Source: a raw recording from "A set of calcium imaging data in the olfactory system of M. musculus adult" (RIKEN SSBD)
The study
In vivo two-photon GCaMP imaging of the adult mouse olfactory system (sensory neuron cell bodies, their axon terminals in glomeruli, and mitral/tufted cell dendrites and cell bodies), comparing activity during nasal airflow and during odors at several dilutions.

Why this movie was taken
It is one recording of many, trial 1 at airflow rate 200 (probably mL/min) in field posterior4; the same field was also filmed at rates 50 and 100, with repeated trials. It shows mitral/tufted cell dendrites in olfactory bulb glomeruli of a living mouse; the GCaMP variant is not recorded. Both panels show the same 509 x 509 µm field (1.99 µm per pixel). Left: fluorescence in gray, fixed contrast. Right: dF/F against the mean of 0-9 s, blurred: black no change, red +30%, yellow +80%, white +150% or more, blue -25%, cyan -50%. 104 frames, 0.429 s apart, 0.0 to 44.2 s, each a 3-frame running mean. Stimulus times are not recorded; onset near 13 s is only inferred from sampled trials of the series, and the end is unknown. No motion or bleaching correction; sniffs are not resolved, and fast flicker or banding may be aliasing. It was not chosen for its content and may be uneventful.

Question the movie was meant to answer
Does calcium signal in mitral/tufted dendrites change during nasal airflow at this rate, and if so where, when and in which direction?

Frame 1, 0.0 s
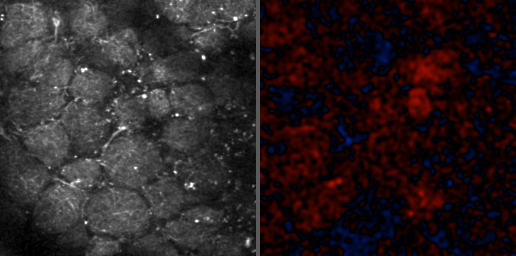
Each rounded territory here is a glomerulus, where axons of olfactory sensory neurons sharing one receptor type contact the apical dendritic tufts of mitral and tufted cells. GCaMP in those tufts makes them visible as finely textured neuropil, mostly about 60-130 µm across. The dark seams between them are probably unlabelled periglomerular cells, glia and vessels, and the bright strands crossing the seams are probably dendritic trunks. One bright body with a tapering process, near the edge of the field, may be an external tufted cell.

Sensory axons release glutamate, which depolarizes the tufts and raises their calcium, while local interneurons can suppress them. In other work, airflow alone can drive sensory neurons, partly mechanically, so the experiment asks whether airflow excites or inhibits each glomerulus.

The network is probably in its ongoing, pre-stimulus state. Most tufts sit near their 0-9 s mean, but a small round glomerulus and its larger, dimmer neighbour are modestly above it, as is another farther down. Because these increases follow glomerular outlines, they probably reflect spontaneous or breathing-related input shared within each glomerulus. A raised dendritic trunk and a lowered branching seam are less certain, since slight tissue movement could produce both.

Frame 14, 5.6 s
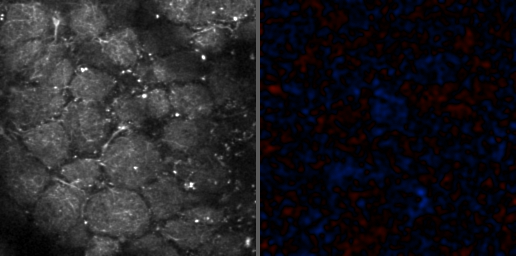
The tufts are still in their ongoing state, with weak calcium fluctuations that differ in timing between glomeruli. The small round glomerulus, raised at the start, has fallen below its mean by about 4-5 s and is nearly back by 5.6 s. The glomerulus beside it does something different, rising at about 2.6 s and dipping slightly by 5.6 s, while the large oval glomerulus farther down is briefly low at about 1-2 s. Because neighbours differ and the changes fill whole glomeruli, separate input or local inhibition to each is plausible. The dips need not mean inhibition, since the baseline includes the earlier highs.

The broad, weak elevation at 0.0 s is gone within a second, so part of it was probably field-wide rather than glomerular. The dendritic trunk and branching seam swap signs at about 3-5 s and then fade. The tissue does not shift sideways by more than about 0.2 µm over this time, so a slight change in focal depth, or calcium in those dendrites, could explain the swap. No coordinated response has appeared.

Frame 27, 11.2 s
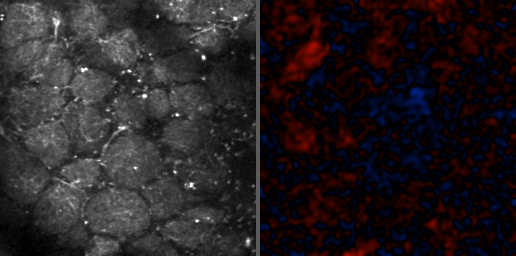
The tufts are still working glomerulus by glomerulus rather than responding together, and nothing yet marks airflow onset (inferred near 13 s). The small round glomerulus recovers, is above its mean at 8.6 s, then falls below it by 9.4 s and stays low. Its larger, dimmer neighbour does not share that swing and is slightly low just as the small one is raised, which supports separate input or inhibition to each. Farther down, a small glomerulus that was low at 5.6 s is raised at 7.3 s, and the large oval one is modestly raised from 7.3 to 9.4 s.

Later, activity shifts to other tufts. One upper glomerulus peaks at 10.3 s and weakens by 11.2 s, suggesting a brief spontaneous or breathing-related burst of excitation. Another, near the putative external tufted cell, grows unevenly brighter from 8.6 s, peaks at about +15% near 10.7 s and is slightly weaker by 11.2 s. Its calcium is probably climbing, since the tissue shows no measurable sideways drift, although the streaky signal leaves a small change in depth possible.

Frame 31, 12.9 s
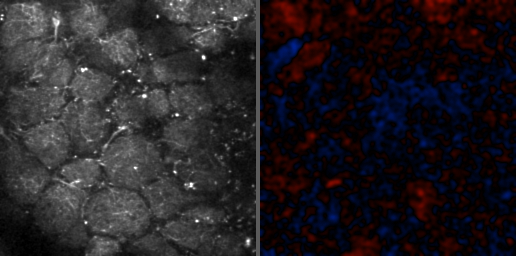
The tufts still show weak, glomerulus-specific activity, with no shared excitation to mark airflow onset. The glomerulus near the putative external tufted cell, about +15% at 11.2 s, declines quickly by 12.0 s but stays slightly raised, so its increase was a transient. At 12.0 s the territory beside it drops below its mean and remains low, meeting it at a sharp border. Inhibition between neighbouring glomeruli through local interneurons could produce this, but so could loss of input or a slight change in depth; sideways movement is unlikely, as the tissue stays in register.

Elsewhere, a glomerulus beside the large oval one rises from 11.6 s, is clearest at 12.0 s and persists more compactly, while the upper corner glomerulus climbs by 12.9 s. The small round glomerulus becomes less depressed as a shallow decrease extends into its neighbours. That may be weak shared suppression or reduced ongoing input, and without a known onset it cannot be assigned to airflow. A crossing dendritic trunk brightens in a short streak, as it did at the start, through either depth change or its own calcium.

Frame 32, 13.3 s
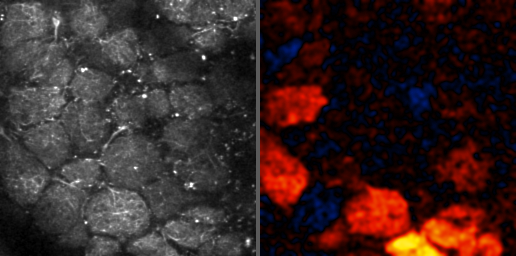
Airflow has probably just reached the nose: within one frame, a subset of glomeruli switches on together, close to the inferred onset. Two glomeruli along one side of the field and the large oval one rise by roughly 20-30%, a cluster at the lower edge rises too, with one member near +75%, and another farther up responds weakly. Each increase fills a glomerulus and stops at its border, and branching dendrites brighten inside the oval one, so this is calcium entry into tufts rather than movement. Because frames are averaged in threes, the true rise is probably sharper and about two to three times larger.

Most neighbours stay near baseline, so the drive is probably receptor-specific: sensory axons responding to airflow, or to trace odor in it, excite their own tufts, perhaps amplified by external tufted cells. The same set switches on in the same frame in repeat trials at this rate, which favours the stimulus over spontaneous activity. The round glomerulus between two responders is slightly low, which could be lateral inhibition, but its decrease was already patchily present at 12.9 s. The small round glomerulus also remains low.

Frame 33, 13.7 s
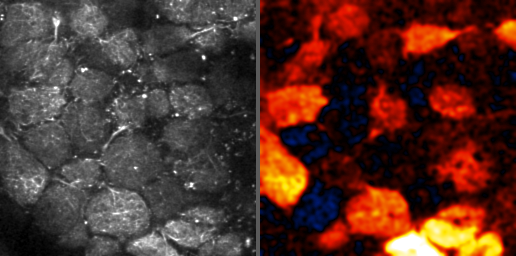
The airflow response, if that is what this is, now recruits a second set of glomeruli about one frame after the first. A wedge-shaped glomerulus and one at the field's edge, both near baseline at 13.3 s, reach roughly +40-50%, and two round mid-field glomeruli rise more weakly. Their later start suggests differing latencies, perhaps because their sensory axons are less sensitive or were reached on a later breath.

The putative external tufted cell and its process brighten along with the glomerulus they lead into, supporting that identity. Among early responders, the lower-edge cluster climbs to about +75-150% and the side glomeruli also gain. The large oval one adds only about 10 points, less than a sustained input would add under the three-frame averaging, so its tufts were probably driven by a brief onset burst that is already falling.

The round glomerulus between responders is now more uniformly low, as are parts of territories above it, which fits lateral inhibition better than before. The small round glomerulus, however, becomes less depressed although both flanking glomeruli activate, so inhibition does not simply follow proximity.

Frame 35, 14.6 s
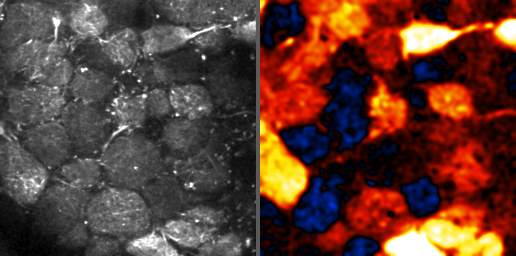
The airflow response is diverging: some tufts keep gaining calcium, some are already losing it, and others are becoming suppressed. The late-starting wedge-shaped glomerulus climbs steadily to the top of the scale near +150%, as does the one at the field's edge, and the dendritic trunk leaving the wedge brightens too, so its excitation probably extends beyond the tuft. The putative external tufted cell's glomerulus and its round neighbour also rise. The large oval glomerulus and the upper side glomerulus peak at 14.2 s and drop by 14.6 s. Since each frame averages three, their strongest drive probably lasted only one or two frames at onset; feedback inhibition or rapidly weakening sensory input could explain this.

Meanwhile the patchy decreases deepen, though only to roughly -5 to -10%, and fill whole glomeruli: the round one between responders, the territories above it, and now one beside the oval glomerulus. Their glomerular outlines and steady growth favour real suppression over movement. Periglomerular or short-axon cell inhibition is a likely source, though lost ongoing sensory input remains possible.

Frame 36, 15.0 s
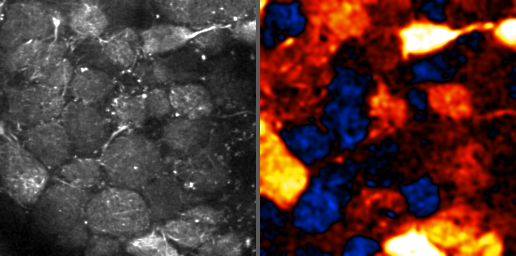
The weaker excitations are now fading while the strongest persist and suppression spreads, so the glomerular pattern is becoming more selective. The upper side glomerulus loses more than half of its response within this one frame, and the large oval one breaks into patches. The two round mid-field glomeruli, the putative external tufted cell's glomerulus and parts of the lower-edge cluster also weaken. The wedge-shaped glomerulus, its trunk and the edge glomerulus stay high, the two tufts near the top of the dF/F scale, where further change would be hidden. Fast sensory adaptation or feedback inhibition of weaker inputs could explain this, as could simple calcium decay between breaths.

Suppressed glomeruli fill in more evenly, and a decrease widens below the wedge. The small round glomerulus, between two activated neighbours, also drops more completely, so its recovery at 13.7 s was brief and weakens that note's argument against local lateral inhibition. A large mid-field glomerulus that never responded stays within about 2% of its mean, so these losses belong to individual glomeruli and not to a field-wide dimming.

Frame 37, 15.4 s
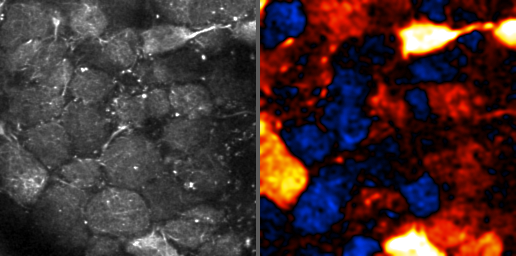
The airflow response keeps narrowing to a few strongly driven glomeruli as weaker tufts lose calcium. The two round mid-field glomeruli, already fading at 15.0 s, drop to patchy remnants. The broad excitation over the upper side territories falls to near baseline, with parts slipping below it, and a glomerulus beside the wedge also starts to dip. The wedge, its trunk and the edge glomerulus stay near their peak, and the lower side glomerulus loses little. At the lower edge, one glomerulus remains strong while its companions decline, so the members of this cluster probably receive separate drive.

Most suppressed glomeruli deepen by only about a point, to roughly -7 to -12%, while the weak responders fall by 10-30 points. Inhibition, or loss of input, in the suppressed tufts is therefore changing much more slowly than excitation is fading in the weak responders. Adaptation or inhibition could silence those responders, as could calcium clearance after a brief input. Small spots along a seam stay raised, possibly dendrites with slower decay, though slight movement is possible.

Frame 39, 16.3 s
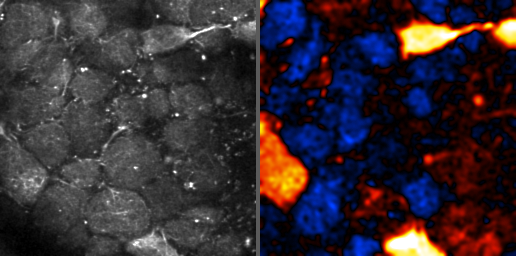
Suppression is spreading into tufts that were recently excited, while the strongest glomeruli stay active. An upper side territory, still slightly raised at 15.4 s, falls below its mean by 15.9 s and is more evenly low at 16.3 s. The glomerulus beside the wedge goes from a patchy dip to a clear decrease within one frame. Calcium clearance alone should stop near the resting level, so an undershoot suggests delayed inhibition by periglomerular or short-axon cells, or loss of ongoing sensory input.

The two round mid-field glomeruli simply return to about baseline, and the lower-edge companions keep fading. Glomeruli suppressed earlier hold or become slightly shallower, which again argues against uniform dimming. The wedge and lower side glomerulus now ease slightly, while the main lower-edge glomerulus stays strong, so sustained drive is probably weakening only slowly there. Branches inside the large oval glomerulus look different, so slight tissue movement may contribute to its remaining patches.

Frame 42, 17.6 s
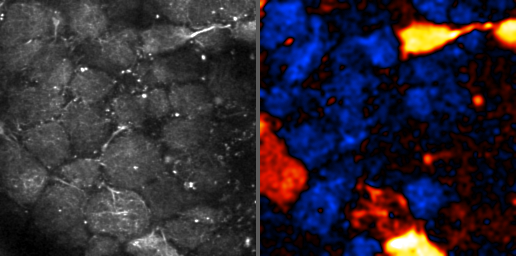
The sustained responses are now separating: the lower side glomerulus loses roughly half its remaining excitation, falling steadily across its whole tuft to about +25%, while the wedge and edge glomeruli ease by less than a fifth and the main lower-edge glomerulus stays above +120%. All share the same airflow period, so the drive is probably fading at different rates, through sensory adaptation or local feedback inhibition. A simple end of stimulation would be expected to make them decay together.

The large oval glomerulus partly re-excites, gaining signal by 17.2 s along its branches and more weakly in the surrounding neuropil, from about +5% to +15%. The same small rise recurs at this moment in repeat trials, so renewed input or release from inhibition is likelier than a focus shift, although the sharper branches and narrow decreases beside them allow a small contribution from one.

Shallow suppression spreads into mid-field glomeruli that were near baseline, without the established decreases deepening much. Weak network-wide inhibition or reduced ongoing input could explain this; a large unresponsive glomerulus changes by only about 2%, so general dimming is at most a small part.

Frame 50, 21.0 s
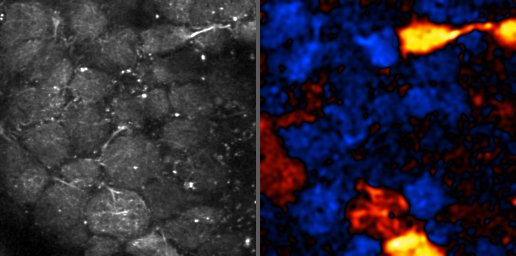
The strongest glomeruli do not simply decay: their excitation waxes and wanes while the lower side one fades, so the drive is uneven in time as well as between glomeruli. The main lower-edge glomerulus falls from about +120% to +94% by 18.9 s, climbs to about +106% near 20 s and is falling again by 21.0 s. The large oval one dips and recovers with it, to about +23% by 20.6 s, strongest along its branches but filling most of its outline, and the wedge also dips and partly recovers. The same dips recur at nearly the same times in repeat trials, so they are probably locked to airflow; a faster breathing or airflow rhythm, seen slowly because of the scan rate, is one possible source.

The lower side glomerulus holds near +24% until about 19.3 s, then drops across its whole tuft to roughly +12% by 21.0 s, so it follows neither partner. Suppression hardly changes, at about -10 to -19% from the upper corner to the glomerulus beside the wedge, suggesting steady inhibition or a steady loss of ongoing input. The weakly raised band above the lower side glomerulus follows a seam, and may be movement.

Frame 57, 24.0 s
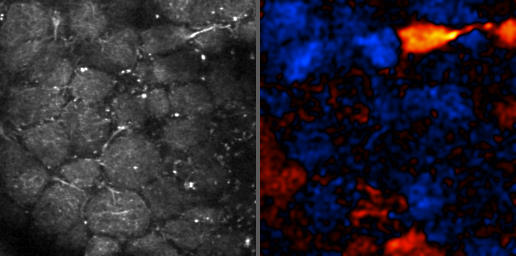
Airflow drive is probably ending: after one more rise and fall, excitation and suppression both collapse toward baseline. The main lower-edge and large oval glomeruli climb together to a second peak near 22.7 s, about +100% and +24%. The lower-edge one then eases, drops to about +57% at 23.6 s and to roughly +22% by 24.0 s, as the oval one shrinks to remnants along its branches. The wedge and edge glomeruli lose less, so their calcium may be clearing more slowly or some drive may persist.

Over the same last frames, the suppressed round glomerulus between responders and several mid-field ones recover to near baseline, and a lower-edge companion swings from below its mean to slightly above, perhaps rebounding from inhibition. Opposite changes at once argue against a field-wide intensity change and fit airflow ending about 10 s after onset. The collapse comes at the same moment in repeat trials, which supports a timed offset although none is recorded. The upper suppressed territories stay low, so their inhibition, or loss of input, outlasts the rest.

The raised band above the lower side glomerulus broadened into a small territory around 22 s before fading, so movement explains it less well than I suggested.

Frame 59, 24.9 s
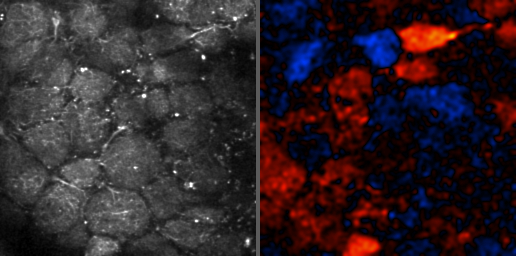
The bulb is probably moving into a post-airflow phase in which a different set of tufts gains calcium as the driven ones lose it. The main lower-edge glomerulus drops from about +22% to near baseline within one frame, while its companion, only slightly raised at 24.0 s, climbs to about +35%. Two adjoining mid-field glomeruli and a small territory below the wedge also start rising at 24.5 s and fill further by 24.9 s. Repeat trials show the same tufts rising at this moment, so an off-response or rebound after inhibition is likelier than a chance spontaneous burst. The edge glomerulus falls clearly, but the wedge eases only slightly, so slower calcium clearance or residual drive remains possible there.

Suppression lifts patchily beside the large oval glomerulus, yet persists beside the wedge and in another upper territory. The large unresponsive mid-field glomerulus barely moves, so these are local changes and not a field-wide brightening. Inhibition, or loss of input, therefore probably ends separately in each glomerulus.

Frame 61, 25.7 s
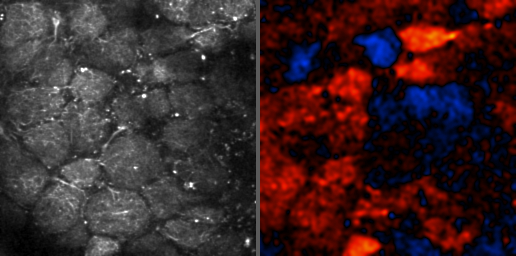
The post-airflow rise is recruiting more tufts, but slowly. The two adjoining mid-field glomeruli keep gaining calcium, and the territory beside them, patchy at 24.9 s, fills in at each frame until the three form a nearly continuous raised region by 25.7 s. This gradual build-up, unlike the abrupt onset at 13.3 s, suits release from inhibition or returning ongoing input better than a synchronous sensory volley. The small territory below the wedge also strengthens, from about +17% to +26%, while the wedge itself pauses in its decline near +39% and the lower-edge companion holds near its new level.

Suppression retreats from the margins of the upper territory, which had been low since the airflow period, leaving a compact core. The glomerulus beside the wedge stays low, and the broad territory below the small riser becomes more evenly low as the small round glomerulus falls again. Increases and decreases still meet at sharp glomerular borders, and the large unresponsive glomerulus stays within about 2% of its mean, so inhibition, or loss of input, probably continues in the low tufts while others are released.

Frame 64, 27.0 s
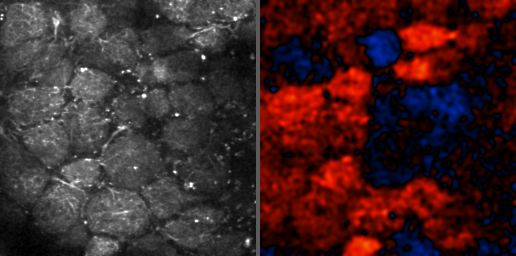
The post-airflow network keeps shifting toward excitation, with gains still set glomerulus by glomerulus. In the adjoining mid-field group, the tuft nearest the field's edge goes from patchy to filled, climbing steadily from about +13% to nearly +25%. A compact glomerulus farther down strengthens slightly, while its larger, dimmer neighbour stays at or slightly below its mean across a sharp border. The large oval glomerulus and the formerly suppressed tuft beside it also start gaining together, each to about +16%. Returning breathing-related input or release from inhibition could selectively raise these tufts. A trunk along the compact glomerulus's margin also brightens, but its thin streak could include slight movement.

Suppression is thinning: the upper territory's compact core breaks into shallower patches by 26.6 s, and the broad low territory below the small riser loses depth in places. The glomerulus beside the wedge recovers little, from about -14% to -11%, so its inhibition, or loss of input, is longer-lasting. The wedge eases a little more, while the lowest raised territory by the field's edge fades, so a uniform brightening cannot explain the pattern.

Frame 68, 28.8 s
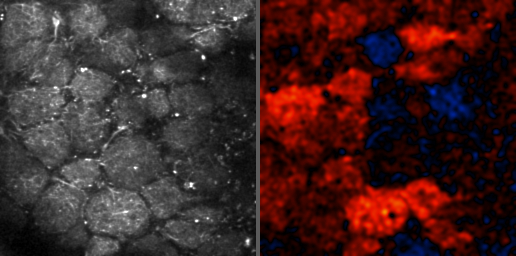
The network remains in its probable post-airflow state, but excitation is moving between tufts rather than simply growing. The large lower glomerulus with the bright central dendrite gains calcium steadily from 27.0 s, filling its outline to about +28%, with the tuft beside it nearly as raised. Meanwhile the compact glomerulus above it holds to 27.5 s, then loses nearly half its excitation, and the small lower-edge glomerulus and the small territory below the wedge also fade. Such opposite changes between neighbours favour separately timed ongoing input or lateral inhibition over uniform brightening or drift.

Suppression keeps lifting unevenly. The upper territory is essentially at baseline by 27.9 s, and the broad low territory shrinks to one core as the small round glomerulus rises just above its mean. The glomerulus beside the wedge recovers slowly, to about -7%, so inhibition, or loss of input, lasts longer there than elsewhere but is lifting. The streak along the compact glomerulus disappears by 27.9 s, slightly ahead of most of its tuft's decline, and a curved decrease develops along another trunk; slight movement probably contributes to both.

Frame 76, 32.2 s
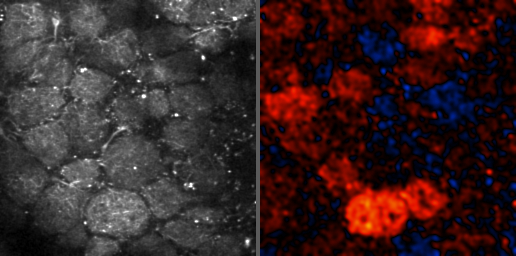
The post-airflow network is narrowing again: the large lower glomerulus holds the strongest excitation while weaker tufts lose calcium. Its signal rises a little further by about 30 s, to roughly +33%, then stays there. Its central dendrite stands out less over the same period, and the tissue steps sideways by just under 1 µm at about 30-31 s, so focus may have shifted too; still, an increase filling the whole tuft up to its border points to real, sustained input. The tuft beside it stays raised.

Elsewhere, the small territory below the wedge falls to a faint remnant by 30.5 s. The two adjoining mid-field glomeruli weaken slowly, and the territory below them breaks up toward baseline. Returning drive may be waning in these tufts.

The small round glomerulus dips below its mean at 30.0 s, briefly extending its neighbour's decrease, but is back slightly above it by 32.2 s, so this was a passing fluctuation. The glomerulus beside the wedge begins to break into patches, at about -6%. Weak local inhibition, or reduced input, therefore persists there well beyond the probable end of airflow.

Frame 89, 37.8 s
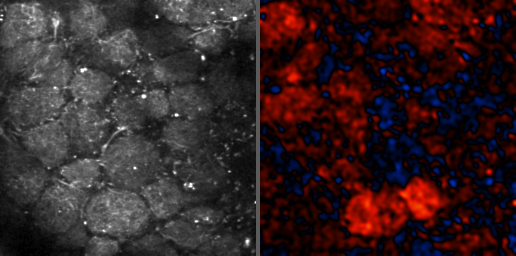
The large lower glomerulus is losing its prolonged excitation while the tuft beside it keeps its own, so they are probably driven separately. The large one holds near +34% to about 33.9 s, then eases and drops faster after 36.0 s to roughly +19%, losing about 40% of its signal on both sides of the tuft. Its neighbour fills in at its once-dim centre and becomes the stronger of the two, at about +27%. Waning input or lateral inhibition could explain this. Because the loss is shared across the tuft, it probably reflects weaker common input rather than a few dendrites falling silent, and the tissue stays in register, so sideways drift is not the cause.

Suppression continues to lift: an upper glomerulus still low at 35.2 s is near baseline by 36.9 s, as is most of the small round glomerulus's larger neighbour. The small round one swings above its mean at 33.0 s, below it by 35.2 s and slightly above it at 37.8 s, resembling its pre-airflow fluctuations. A shallow new decrease in the large glomerulus above the pair and a rise in the upper corner likewise suggest that ongoing, glomerulus-specific activity is returning.

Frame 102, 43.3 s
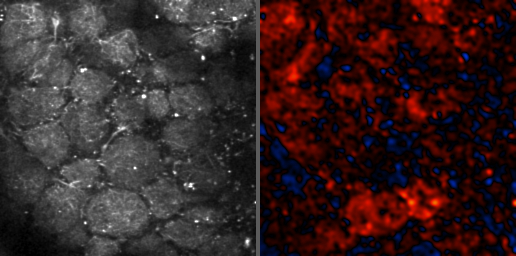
The network is settling back into weak, independently timed glomerular activity, and the last prolonged excitations are fading. The large lower glomerulus eases to about +14% by roughly 40 s and then holds. Its neighbour stays strong until then, and afterwards breaks from a filled tuft into a few bright patches. This staggered decline again suggests separate drives that are waning through less input or more local inhibition. The patches may be individual dendrites that remain active, though a slight focus shift could produce similar texture.

Other tufts fluctuate briefly. One upper glomerulus drops below its mean around 39.5-40.3 s and recovers by 41.6 s, while the small round glomerulus becomes more clearly raised by 41.6 s, as its larger neighbour is briefly low again. The shallow decrease in the large glomerulus above the pair mostly clears by 40.3 s and returns only in patches. These changes resemble pre-airflow activity, probably spontaneous or breathing-related. A curved decrease along a lower glomerulus's border fits tissue drift better than inhibition.

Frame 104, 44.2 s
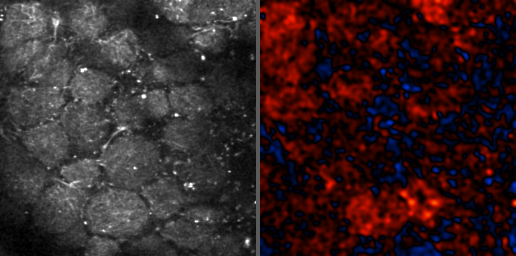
The network ends the recording in weak, glomerulus-specific activity, with no new coordinated response. The small round glomerulus loses about a third of its late rise by 44.2 s, while the dim territory on one side of it slips below its mean, another of the small, separately timed swings seen before airflow. The large lower glomerulus holds at about +14% and its neighbour keeps its few bright patches, so some drive still reaches these tufts.

In the upper corner territories, an oblique raised streak fades as the dendritic strands beneath it become less distinct, and the surrounding tufts look more evenly raised. A slight focus shift probably explains the streak; the broader rise may be real input, but slow drift or brightening could contribute.

Overall, the probable airflow period excited a subset of glomeruli and suppressed others, with responses fading at different rates. The same onset and collapse recur at the same times in repeat trials of this field, so they are very probably tied to the stimulus; because no stimulus times are recorded, attribution to airflow itself remains an inference.

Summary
In each glomerulus, sensory axons excite mitral/tufted tufts while local interneurons can suppress them; GCaMP reports the resulting calcium. Until 12.9 s, tufts fluctuated weakly and independently. At 13.3 s several glomeruli switched on together, with others following at 13.7 s, and the strongest reached the top of the scale, at least +150%. Some early responders, such as the large oval glomerulus, gave mainly a brief onset burst. From 14.2 to 17.6 s, weaker responses faded, some falling below baseline, and suppression filled many other glomeruli. The wedge, edge and main lower-edge glomeruli stayed strong, the lower-edge and oval ones waxing and waning together, suggesting continued but fluctuating drive, while the lower side glomerulus decayed faster, probably through adaptation or inhibition. At 23.6-24.9 s the lower-edge glomerulus collapsed and several suppressed tufts recovered, probably marking airflow offset. The wedge faded slowly, while different tufts rose and the glomerulus beside the wedge recovered only gradually, still slightly low at 32 s. The large oval lower glomerulus held near +33% from about 30 to 34 s, then waned. By 44.2 s weak, glomerulus-specific activity had largely returned.

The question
Yes, very probably. Dendritic calcium clearly changes, in both directions and glomerulus by glomerulus. Excitation starts at 13.3 s and is widespread by 13.7 s; by 17.6 s only a few tufts remain strongly excited while many are reduced by roughly 10-20%. Opposite changes within glomerular borders rule out uniform brightening or bleaching as the main cause. Sideways movement is under 1 µm throughout, although depth changes could affect trunks and fine branches. The 27.0 s frame shows a different, later pattern, and 44.2 s a near return to baseline. Three repeat trials at this rate show the same glomeruli switching on at 13.3 s and the main lower-edge one collapsing near 24 s, so the response is reliable and locked to the trial. In the single trials examined at rates 50 and 100, that glomerulus started equally strongly but was near baseline by 17.6 s, against about +120% here, so sustained drive may depend on rate. Stimulus times are unrecorded, and airflow cannot be separated from trace odor.

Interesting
1. Some upper and upper side tufts were excited at 13.7 s, low by 17.6 s and raised at 27.0 s, and the upper side one did the same in repeat trials. This could be delayed inhibition followed by rebound. The sequence is fairly certain, its cause is not. Sniff recording, plus blocking GABA receptors, would test it.

2. The glomerulus beside the wedge, briefly excited at onset, was suppressed by up to about 19% until probable offset and took roughly another 8 s to approach baseline, while its neighbour was excited. Long-lasting lateral inhibition or lost sensory input could explain this. I am confident of the persistence, not the mechanism. Imaging sensory terminals and tufts together, or silencing short-axon cells, would separate these.

3. The wedge and edge glomeruli rose together, and a bright process ran from the wedge toward the edge one at 17.6 s. They may share similar drive; a physical link is speculative, since mouse mitral cells usually enter one glomerulus. A z-stack with sparse labelling would trace the process, and odor panels would compare their tuning.

